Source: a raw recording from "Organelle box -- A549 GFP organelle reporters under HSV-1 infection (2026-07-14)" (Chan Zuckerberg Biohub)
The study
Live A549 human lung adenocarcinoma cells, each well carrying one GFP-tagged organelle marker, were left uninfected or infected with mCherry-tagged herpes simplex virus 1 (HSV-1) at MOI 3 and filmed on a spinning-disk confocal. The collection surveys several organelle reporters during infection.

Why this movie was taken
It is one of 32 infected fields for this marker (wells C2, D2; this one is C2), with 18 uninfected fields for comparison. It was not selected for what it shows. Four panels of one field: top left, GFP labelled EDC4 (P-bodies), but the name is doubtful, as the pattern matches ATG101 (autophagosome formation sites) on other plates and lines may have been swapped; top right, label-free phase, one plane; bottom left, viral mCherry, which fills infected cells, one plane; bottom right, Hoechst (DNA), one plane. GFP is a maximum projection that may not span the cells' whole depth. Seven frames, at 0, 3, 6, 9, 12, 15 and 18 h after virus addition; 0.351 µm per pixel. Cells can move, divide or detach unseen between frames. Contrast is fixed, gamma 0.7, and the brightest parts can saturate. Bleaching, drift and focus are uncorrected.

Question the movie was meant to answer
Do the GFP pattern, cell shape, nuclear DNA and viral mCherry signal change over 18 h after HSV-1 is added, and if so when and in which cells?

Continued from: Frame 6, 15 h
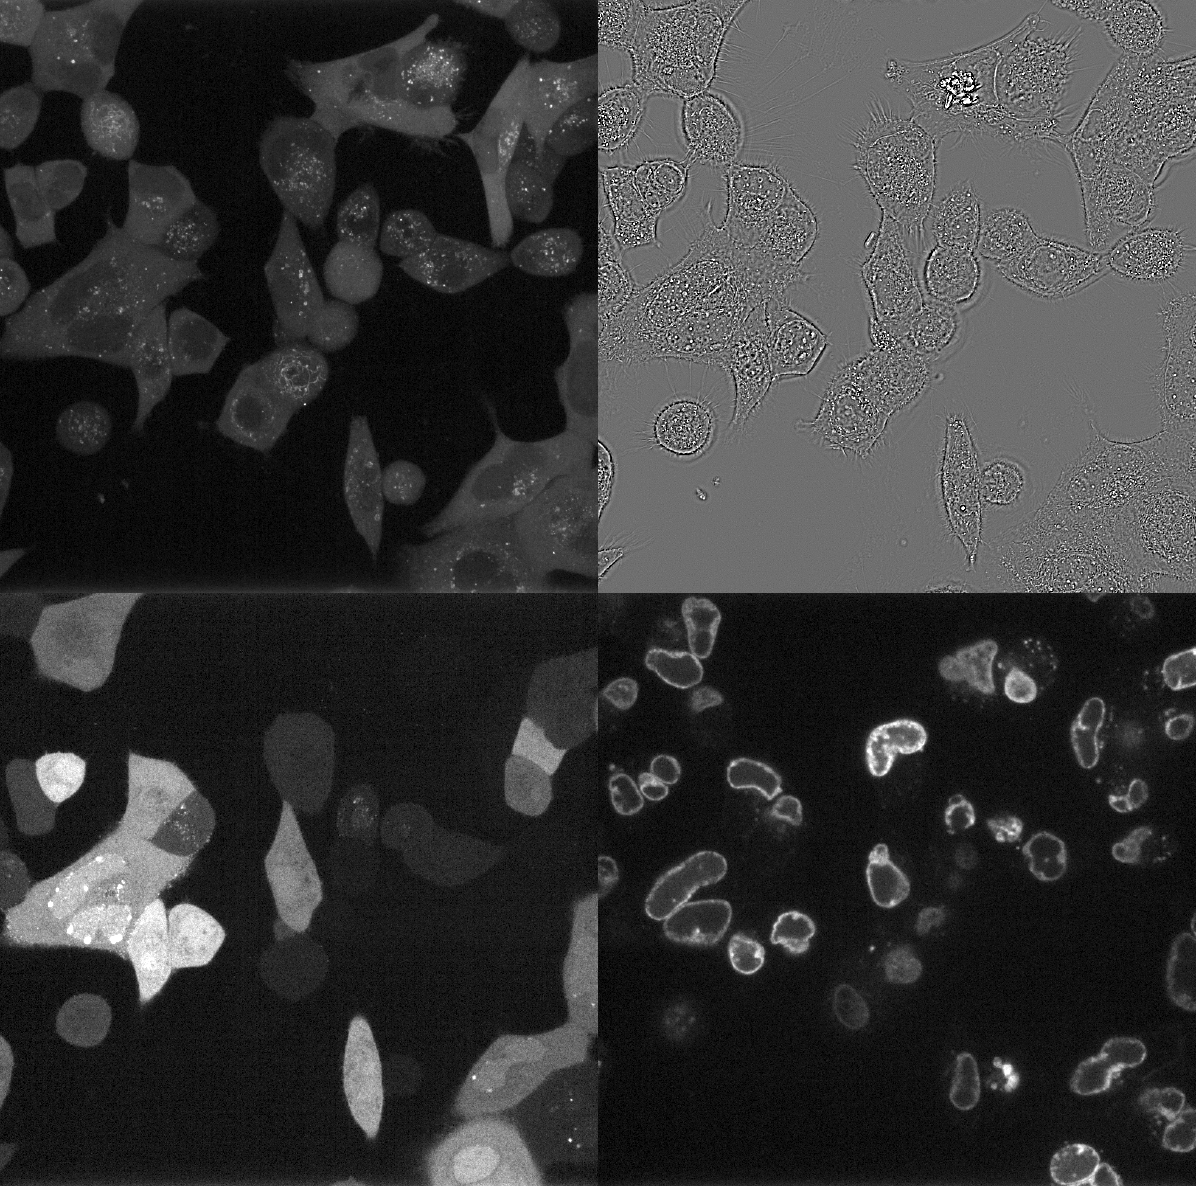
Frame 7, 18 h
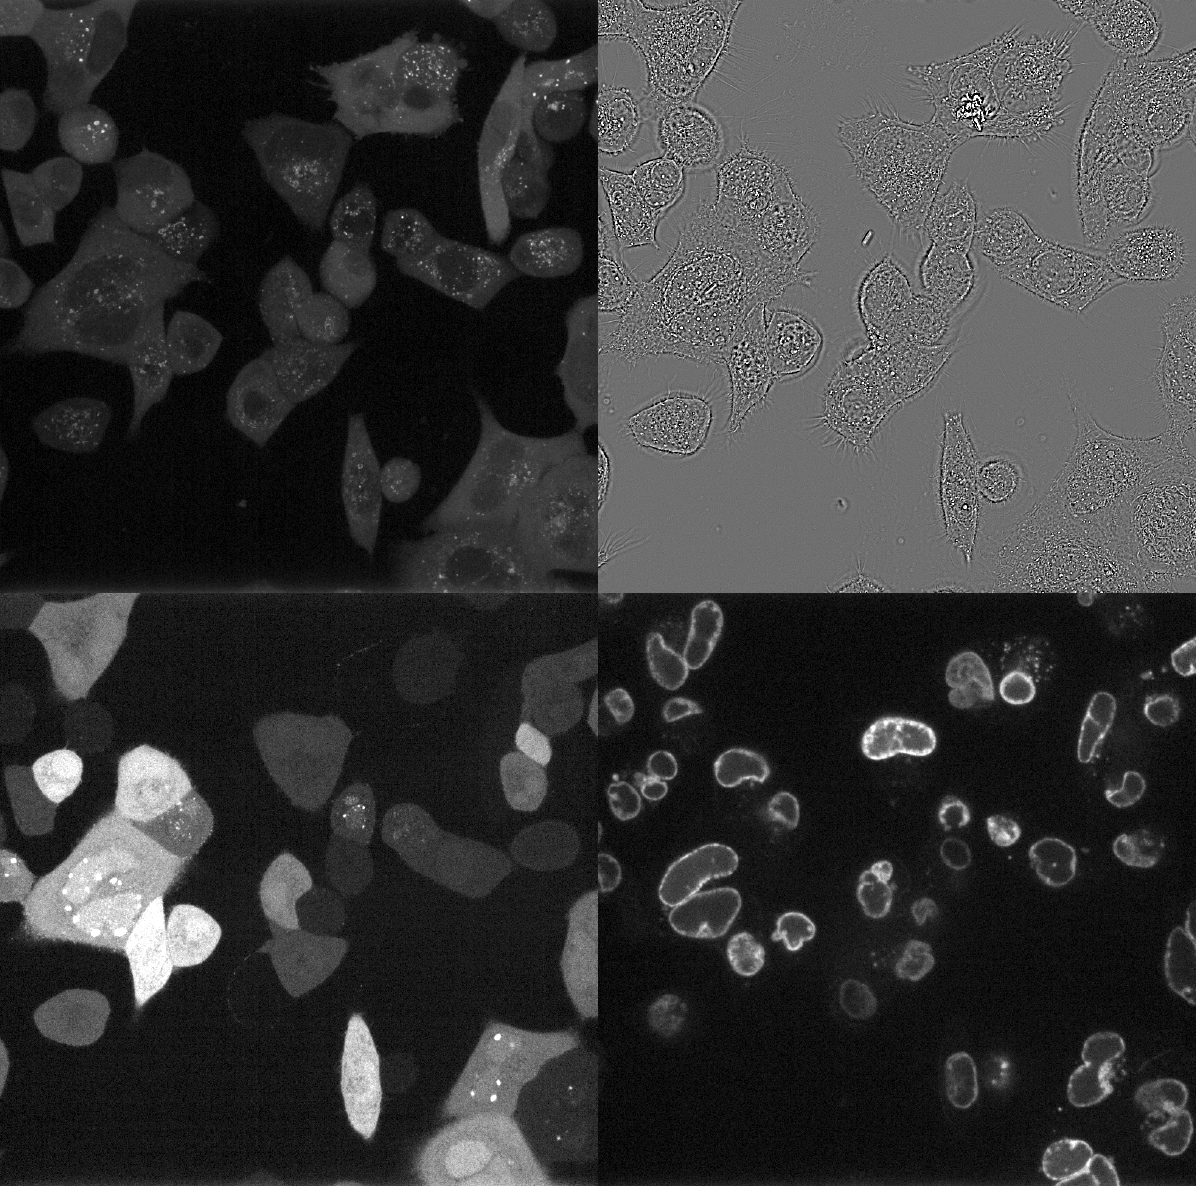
HSV-1 gene expression is still deepening and reaching late cells at 18 h. The upper neighbour of the binucleate cell has brightened strongly, and mCherry is now clear in a round cell at upper left, one at right, and one of the pair beside the bright phase cluster. That last cell's compact, bright nucleus is now a hollow rim, while its mCherry-negative partner keeps textured chromatin, so remodelling again tracks infection cell by cell. The spindle-shaped cell, hollow-nucleated since 12 h, is the exception, its mCherry still barely above the surrounding glow.

Thin dotted lines of mCherry, roughly 20 and 35 µm long, now trace the free edges of two mCherry-negative cells, the partner and a lower-central one. They may be released virus or fine processes of positive neighbours; the reporter cannot distinguish these.

Large mCherry bodies have grown in the lower-right cell, where small ones were visible at 15 h, and in one probable daughter. They are probably viral protein assemblies, though strong expressors without them show they do not simply follow mCherry level.

The coarse perinuclear GFP structures in the lower-central positive cell have dispersed into small puncta as its mCherry rose, another case supporting a transient response. That cell and the isolated rounded one, up from about 270 to 350 µm², have partly respread, so rounding is reversible here. Sharp mCherry boundaries persist, with no sign of widespread fusion or lysis.

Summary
HSV-1 delivers its genome to the nucleus, expresses its genes and builds replication compartments there, displacing host chromatin. These A549 cells showed that sequence out of step, probably because genome dose and entry time differed. At 0 and 3 h viral mCherry was at background. By 6 h a few cells were positive, some with hollow, bright-rimmed nuclei, while cells across the sheet had retracted. Between 9 and 18 h expression deepened and late cells joined, until most cells were positive and most nuclei rimmed. Replication compartments were inferred from Hoechst, not labelled directly.

Two neighbouring cells apparently fused between 6 and 9 h into one binucleate cell; mCherry boundaries elsewhere stayed sharp, so neither widespread fusion nor lysis was evident. The GFP-tagged protein kept a diffuse pool throughout, and puncta in most cells. At 12 to 15 h it formed coarse, partly strand-like structures in some rounded, weakly positive cells, and these later broke into puncta. Some rounded cells respread by 18 h.

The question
Yes for mCherry, nuclear DNA and cell shape; partly for GFP. Viral mCherry is absent at 0 and 3 h, present in a few cells at 6 h, then rises and spreads through 18 h. Nuclear DNA changes from textured to rimmed, from 6 h, cell by cell; such rims are almost absent in the two uninfected fields examined. Cells retract by 6 h, including mCherry-negative ones: cover falls from about 80% to 41% of the field by 18 h, and falls in two other infected fields, while it rises from about 60% to 95% in the uninfected ones. Retraction therefore goes with infection, although few fields were compared. GFP changes are inconsistent between cells. Its diffuse signal dims by about a third from 9 to 18 h, against 10% or less in the uninfected fields, so bleaching alone is unlikely; host shutoff by HSV-1, known from other work (PMC7925104), could explain it. Marker identity remains unresolved.

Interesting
1. Chromatin displacement can precede strong mCherry. The upper-central nucleus was hollow at 15 h while its cell was still faint, and a spindle-shaped cell was hollow-nucleated from 12 h yet barely positive at 18 h. Replication may begin before the reporter accumulates. Fairly sure of the order, less of the cause. Test: image ICP4 or ICP8 with the reporter every 15 minutes, with and without a viral polymerase inhibitor.

2. Some infected cells build large mCherry bodies, most strikingly along both nuclei of the fused binucleate cell at 15 and 18 h, while equally bright cells lack them. They may be viral protein assemblies, since some fluorescent tags on the capsid protein VP26 make it aggregate in nuclei (PMC3432071), though which protein is tagged here is unknown; lysosomes holding stable mCherry are the alternative. Their presence is certain; their nature and depth are not. Test: z-stacks with capsid, lamin and LAMP1 staining, and correlative electron microscopy.

3. The GFP-tagged protein forms transient coarse structures in newly positive cells. This could be a brief autophagy or P-body response that the virus then suppresses; in monocytic cells HSV-1 induces autophagosomes only transiently, early on (PMC4980660). Low to moderate confidence: four cells, and rounding could crowd puncta in projection. Test: verify the tag, then compare ICP34.5 and vhs mutants.

